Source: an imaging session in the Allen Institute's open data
# A motor cortex neuron that fired as the spout left and fell quiet as it arrived

For eight minutes, one neuron in a mouse's motor cortex controlled a water spout. The more active the cell, the faster the spout slid toward the mouth. The mouse earned 36 rewards in 42 trials, yet the neuron's two most dependable habits were no help. It burst when the spout was pulled away between trials, when its activity could earn nothing. And it fell quiet over the last millimetre of travel, when the tongue was already licking and the water had not yet come.

Many cells around it were busiest during that lull. More than half of the active cells joined the lick bout, in three successive waves. The largest wave lasted through the wait for water and faded within about a second of its arrival, even though licking carried on. Performance did not improve during this session. It shows what a patch of superficial motor cortex does as a mouse gets a drink, and how that can work against a task that depends on a single cell.

## The circuit and the task

Layer 2/3 of motor cortex sits between incoming signals and the deeper neurons that send commands to the brainstem and spinal cord. Other work shows that the upper layers receive input from both sensory and motor thalamus (Yamawaki and colleagues, 2014). The rhythm of licking is generated in the brainstem, while the anterolateral part of motor cortex is needed to correct the tongue when it reaches for a target and misses (Bollu and colleagues, 2021).

Here, excitatory neurons 150 µm deep in primary motor cortex were imaged 58 times a second in a male mouse nearly ten months old. They carried the calcium indicator GCaMP8s, concentrated in the cell body. Of these, 161 gave clear activity, and fractions below refer to those active cells unless stated. Activity is given as fractional change in fluorescence (ΔF/F), an indirect and slightly delayed measure of spiking. The mouse was head-fixed in a tube, so there was no running. It had been on restricted water for almost six months and may well have been practised, but its earlier training is not documented.

One cell, the conditioned neuron, drove the spout. After a tone, it had 10 s to move the spout 7 mm, and a lick on the arrived spout released water. Once the mouse had drunk and the neuron was quiet, the spout withdrew for the next trial. In a published version of this task with somewhat different settings, conditioned neurons on average doubled their activity within 40 trials, and most spout movement came in a rush during the last second before reward (Daie and colleagues, 2026, preprint).

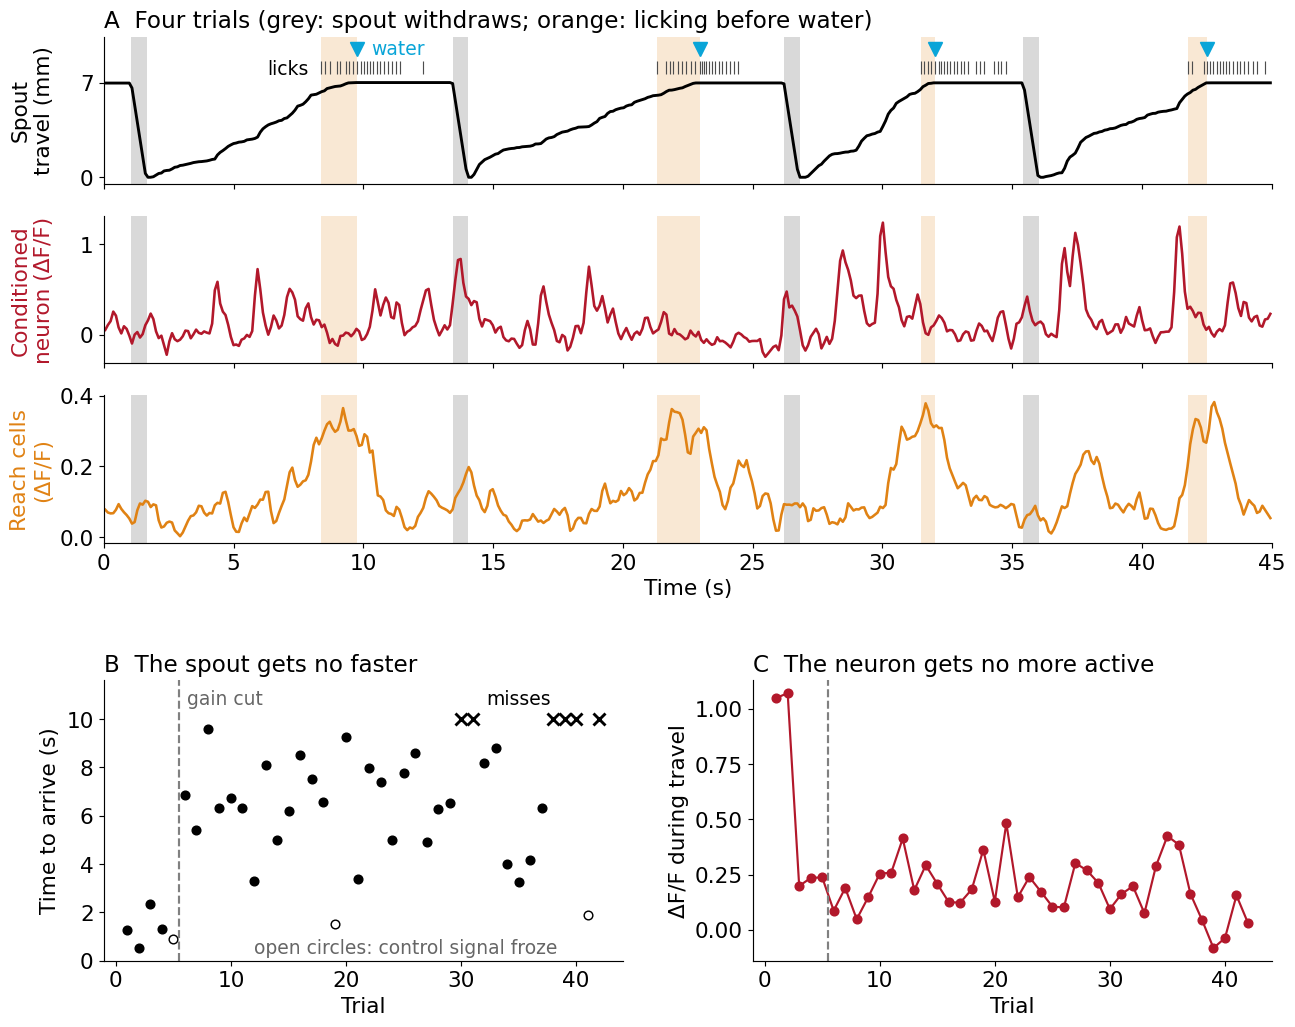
The first five trials were easy, with the spout arriving in a median of 1.3 s. The gain from neuron to spout was then cut 2.8-fold, and over trials 6 to 37 the journey took a median of 6.6 s. That slow approach is useful because it pulls apart events that normally coincide. The tongue first touched the spout at about 6.2 mm, then licked it dry for a median of 1.2 s before water came. On three trials the control signal froze and carried the spout in by itself. Most measurements below come from the 29 normally rewarded trials between 6 and 37.

## The conditioned neuron answers the departing spout

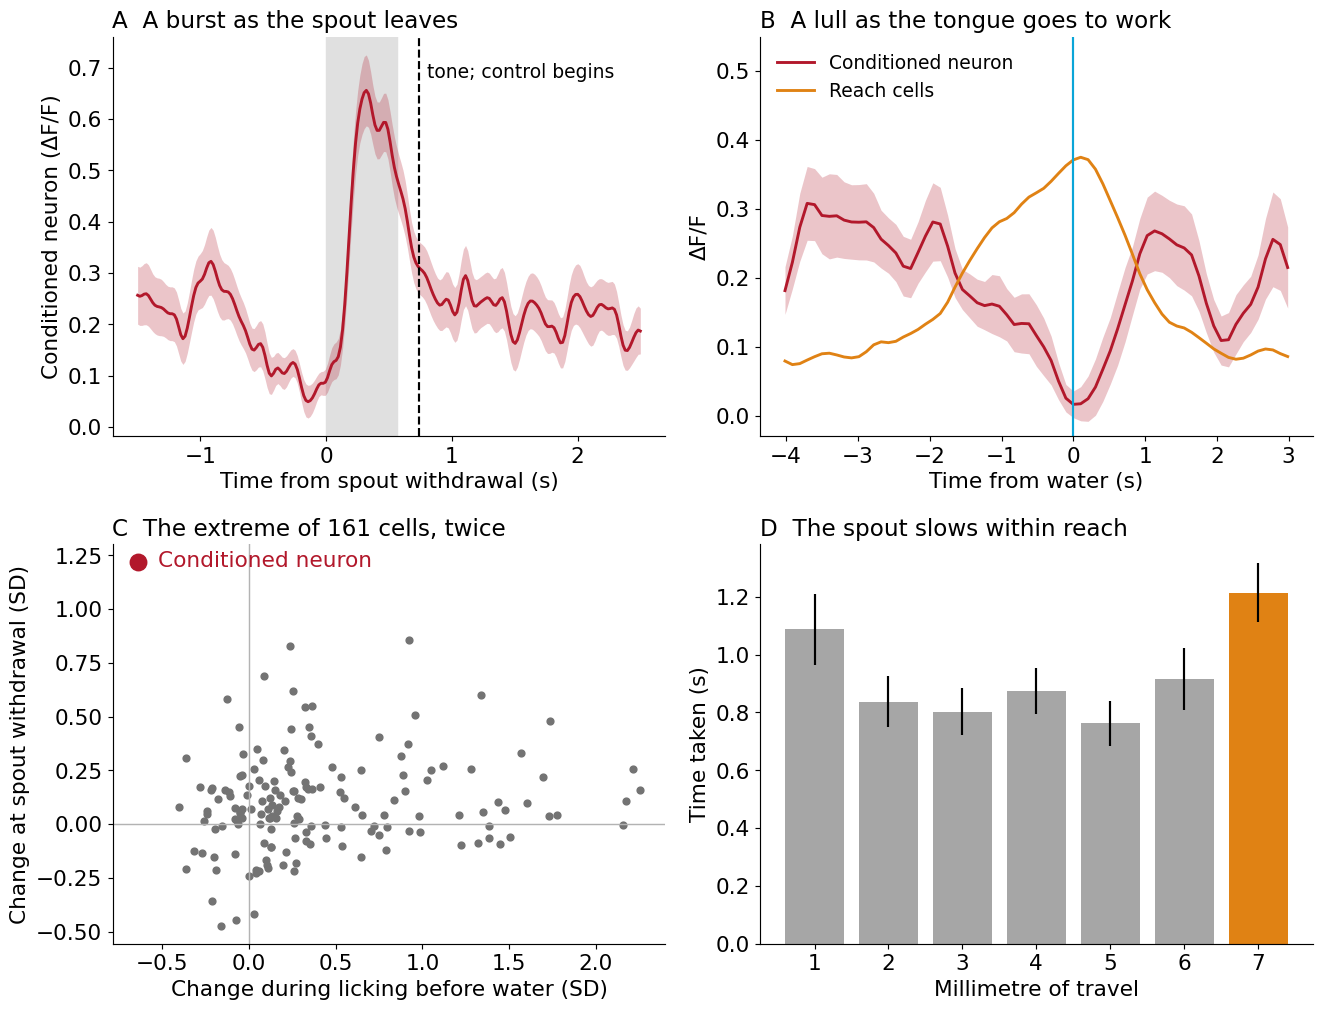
The neuron's most dependable burst came as the spout withdrew (panel A). Its signal rose on 33 of the 37 withdrawals before performance collapsed, from 0.12 ΔF/F to an average of 0.53 across the burst. It was halfway up in 0.2 s and peaked at 0.33 s. The tone that handed it control came at 0.73 s, by which time two thirds of the burst had gone. Bigger bursts did not make the coming trial faster. Withdrawal accounted for only about a quarter of the neuron's bursts, however. About half came during travel, and these were just as large.

Because the apparatus waited for the neuron to be quiet before withdrawing, some rebound is expected by chance. But equally quiet moments elsewhere in the session were followed, on average, by no more than 0.2 ΔF/F. The tissue surrounding the cell barely changed, by 0.01.

Only 13 of the 161 cells (8%) responded clearly to withdrawal, and the conditioned neuron responded most strongly relative to its own variability. The other twelve kept it company at other times too. Away from withdrawals and licking, their median correlation with it was 0.21, against 0.04 for the remaining cells. They were not a separate class, since about two thirds of them also became active around the lick bout.

The neuron therefore seems to share an input with a small set of cells. That input could carry the touch or sound of the fast-moving spout, which in the published task bears a pole that the whiskers can feel. It could also accompany a movement that the spout provokes. A rise time of 0.2 s allows either.

## It falls quiet just when it is needed

From the first tongue contact until just after the water, the conditioned neuron dropped from its early-trial level of 0.23 ΔF/F to 0.04. It fell on 26 of 29 trials. In that same interval 53 cells became reliably more active. Only a handful became less active, and this neuron fell furthest (panel C), although a fall is easiest to see in a bright cell that is usually busy. About a second after water it was back at its usual level, with the mouse still drinking.

The lull had a cost. The last millimetre took 1.21 s on average, compared with 0.84 s for each of the five before it (panel D). The first millimetre was also slow, at 1.09 s. Where the published mice finished with a rush, this one slowed its own reward as it began to lick for it.

One plausible mechanism is local inhibition. The many cells recruited by licking would excite interneurons, which would silence cells outside that group. The mirror-image time courses in panel B fit this idea. Against it, trials with stronger lick-related activity did not have deeper lulls; the weak trend ran the other way. The neuron may simply lose its excitatory input when the mouse stops some other movement in order to lick.

## Success came without improvement

The gain cut gave the neuron a reason to fire more, and it did not. Its activity during travel averaged 0.22 ΔF/F over the first sixteen hard trials and 0.21 over the next sixteen. The data exclude a rise of more than about a third between those halves. Arrival times did not shorten. Nor did the neuron favour the time when it had control: it averaged 0.21 during travel before licking, and 0.22 between trials, outside licking and withdrawal. Its largest bursts of the whole task came after the very first reward, when they only held up the next trial.

The mouse nevertheless won 30 of those 32 trials, because the spout advanced whenever the signal exceeded its typical resting level. Ordinary ongoing activity went much of the way. The neuron's activity from a rest period before the task would have brought the spout home in time on 58% of attempts. Cell bodies in general were about 6% brighter during the task, though the background was not, and that small lift would raise the figure to 79%. It could reflect arousal or a slight shift of focus. About a third of the drive came from very fast fluctuations that are mostly measurement noise.

One possible reason for the lack of improvement is that there was little pressure, since water came on almost every trial. A further guess concerns timing. If reward strengthens the inputs to cells that have just been active, this neuron was badly placed, because it was at its quietest when water arrived. The session is also short, and a slower change would have been missed.

## Three waves of cells span the lick bout

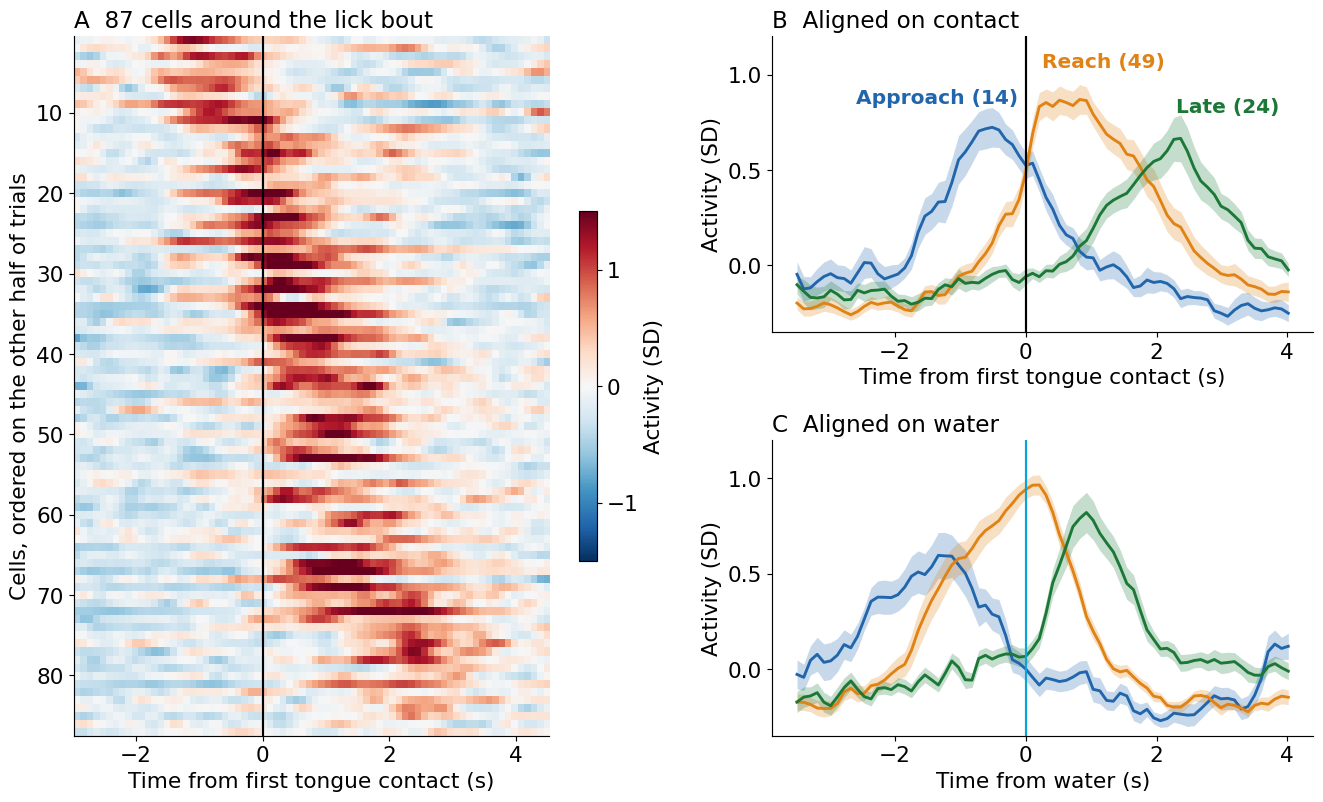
The population was organised around getting the water. In all, 87 of the 161 active cells (54%) became reliably more active just before contact, during dry licking, or during drinking. In a count of 185 cells that included quiet ones, the share was about a third. No cell showed a clear rise to the tone, although the withdrawal just before it makes a small response hard to see.

Grouped by their strongest phase, the cells form three waves. Fourteen approach cells rose about 1.2 s before the tongue first touched the spout and subsided about 0.3 s after contact. Forty-nine reach cells, named here for the tongue's reaching, were halfway up within about 0.1 s of contact and held on through the dry licks. Twenty-four late cells rose about 0.3 s after water and peaked at 0.9 s. Average responses were roughly 0.2 ΔF/F in approach and late cells and 0.3 in reach cells.

The groups are divisions of a continuum, but the order is stable. Of the 87 cells, 71 preferred the same phase in two separate halves of the trials, about twice as many as chance would give. The sequence also stretches to fit the trial. Each extra second of waiting for water delayed the late cells' peak by most of a second and left the approach cells' timing unchanged. The waves are therefore probably advanced by events such as contact and water, and are not a fixed chain that runs by itself once started.

The names describe timing only. The lick sensor registers contact, so approach cells could be sensing the nearing spout, preparing to lick, or accompanying licks that fell short. Late cells are not pure reward detectors, because they also became active toward the end of the two lick bouts that earned nothing. They may mark a change of mouth movement or the winding down of a bout.

Image movement and background glow are unlikely explanations. The waves peak at different times within one field, and 80 cells still responded when the surrounding glow was removed more severely. Inactive patches of the image showed almost no such responses.

## The reach cells let go after water while licking continues

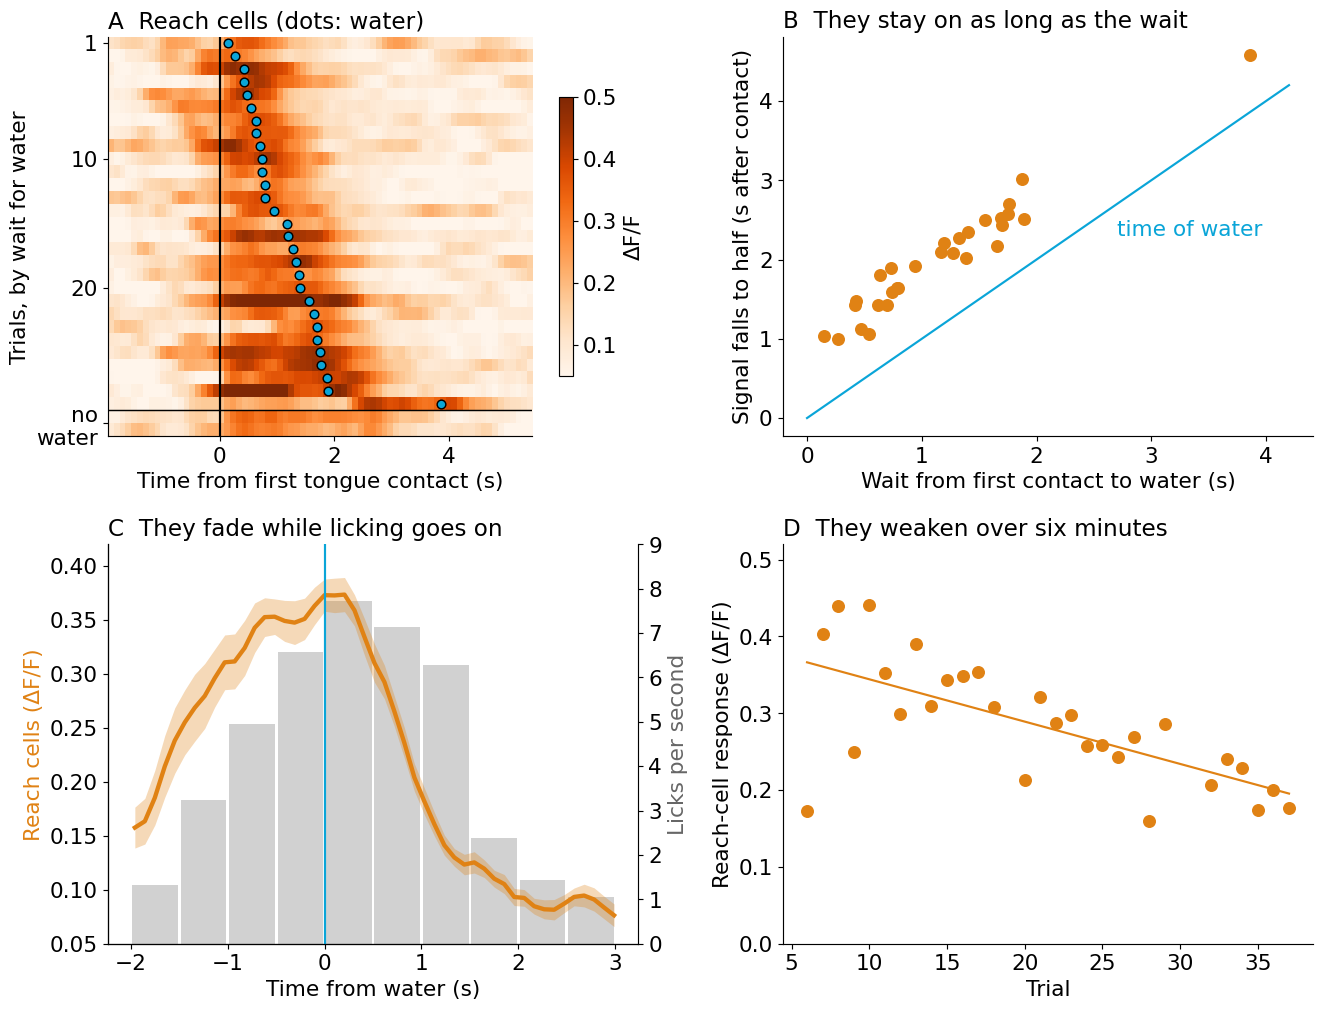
The reach cells look at first like simple lick neurons, but they let go too early. Their signal fell to half its peak 0.85 s after water, and between 0.73 and 0.95 s on half of all trials. Each extra second of waiting prolonged their activity by 0.97 s (panels A and B). Calcium signals outlast spikes, so the firing itself must have dropped sooner.

The lick bout ran on for a median of 1.6 s after water and outlasted the reach cells on all 29 trials. On the 21 trials with a wait longer than 0.7 s, the tongue made 6.4 licks a second just before water and 6.2 licks a second at 1.0 to 1.6 s after it. Between those two moments the reach cells' response fell by three quarters, from 0.28 to 0.07 ΔF/F above their early-trial level, and 47 of the 49 cells declined. The rhythm actually quickened with water, from 159 ms between licks to 131 ms. On six occasions the mouse paused after drinking and then gave the spout a short run of further licks, and these did not recruit the reach cells at all.

Water came just as the spout stopped moving, so either event might have been the signal. Two near misses help separate them. On those trials the spout halted less than 0.1 mm short, and the mouse licked it for 3 to 4 s without reward. The reach cells stayed active for about 3 s after contact. A little over a second after the spout had stopped, they still held 90% of their response on one trial and 55% on the other, against at most 35% on comparable rewarded trials. Two trials are thin evidence, but both point to water.

These cells thus distinguish licking to get water from licking to drink it. A reasonable interpretation is that cortex is engaged while the tongue is aimed at an uncertain target, and leaves the rhythm to the brainstem once water is flowing. That would parallel the role of anterolateral motor cortex in correcting the tongue. Expectation of reward, or a posture held until the water comes, would give the same pattern. The reach cells also sometimes rose with no recorded contact, so touch on the tongue is not their only trigger.

## The reach cells weaken, and then the task stalls

Over six minutes the reach cells lost about a third of their response, from 0.34 ΔF/F on the first ten rewarded hard trials to 0.22 on the last ten (panel D). The trend was downward in 38 of the 49 cells. Late cells fell by a similar fraction, though less consistently. The conditioned neuron's withdrawal burst held steady. The approach cells also showed no loss, at 0.21 and then 0.20, but they varied too much between trials to rule one out.

General fading of the image cannot explain the decline, because the typical reach cell's resting brightness changed by only about 1%. Drift of focus may contribute, since cells that dimmed lost more. Still, the reach cells whose resting brightness stayed within 5% lost about a fifth of their response.

Behaviour shifted alongside. The first tongue contact moved from 6.0 to 6.3 mm of travel, so the mouse was letting the spout come closer. Waning vigour, perhaps from easing thirst, could account for both changes. However, reach distance did not predict the response from trial to trial once the slow trend was allowed for, and adaptation within the circuit remains possible.

Four of the last five trials then failed without a single tongue contact. The spout stopped between 3.6 and 5.8 mm, short of where the tongue had lately been meeting it. The conditioned neuron's bursts during travel fell from about 18 a minute to about 10, none of them large, and its withdrawal burst was weak before all four failures. Its resting fluorescence also dipped by about 11%, and the background by 5%, enough to remove much of the spout's free ride. The rest of the population was about as active early in these trials as before. On the one late trial when a frozen control signal delivered the spout anyway, the mouse drank promptly, so it was still willing to take water. A quieter state and a slight optical change may both have played a part in the stall.

## Neighbours and previous trials predict little

Cells that lay close together were no more alike than other cells. Exact positions were unavailable, but close neighbours could be recognised because they share surrounding tissue. Their activity correlated at about 0.05, the same as for other pairs. Responsive neighbours belonged to the same wave 37% of the time, against 41% expected by chance. On this coarse measure the three waves are intermingled, which suggests that a cell's particular inputs matter more than its location.

One trial also left little trace on the next. With slow trends set aside, the conditioned neuron's activity on successive trials correlated at only 0.05. The reach cells showed no consistent carry-over either, whether from their own previous response or from the length of the previous wait for water.

## What this session adds

In this one mouse, superficial motor cortex divided the act of getting a drink into approaching, reaching and finishing, and its largest group of cells let go soon after water came, before the tongue stopped. The neuron given control of the spout ran against that pattern. It was the field's strongest responder when the spout left and its most suppressed cell during the reach. A conditioned neuron can thus carry ties to behaviour that do nothing for its task, or even hinder it. Whether longer or harder training would have overturned those ties is something these eight minutes cannot say.

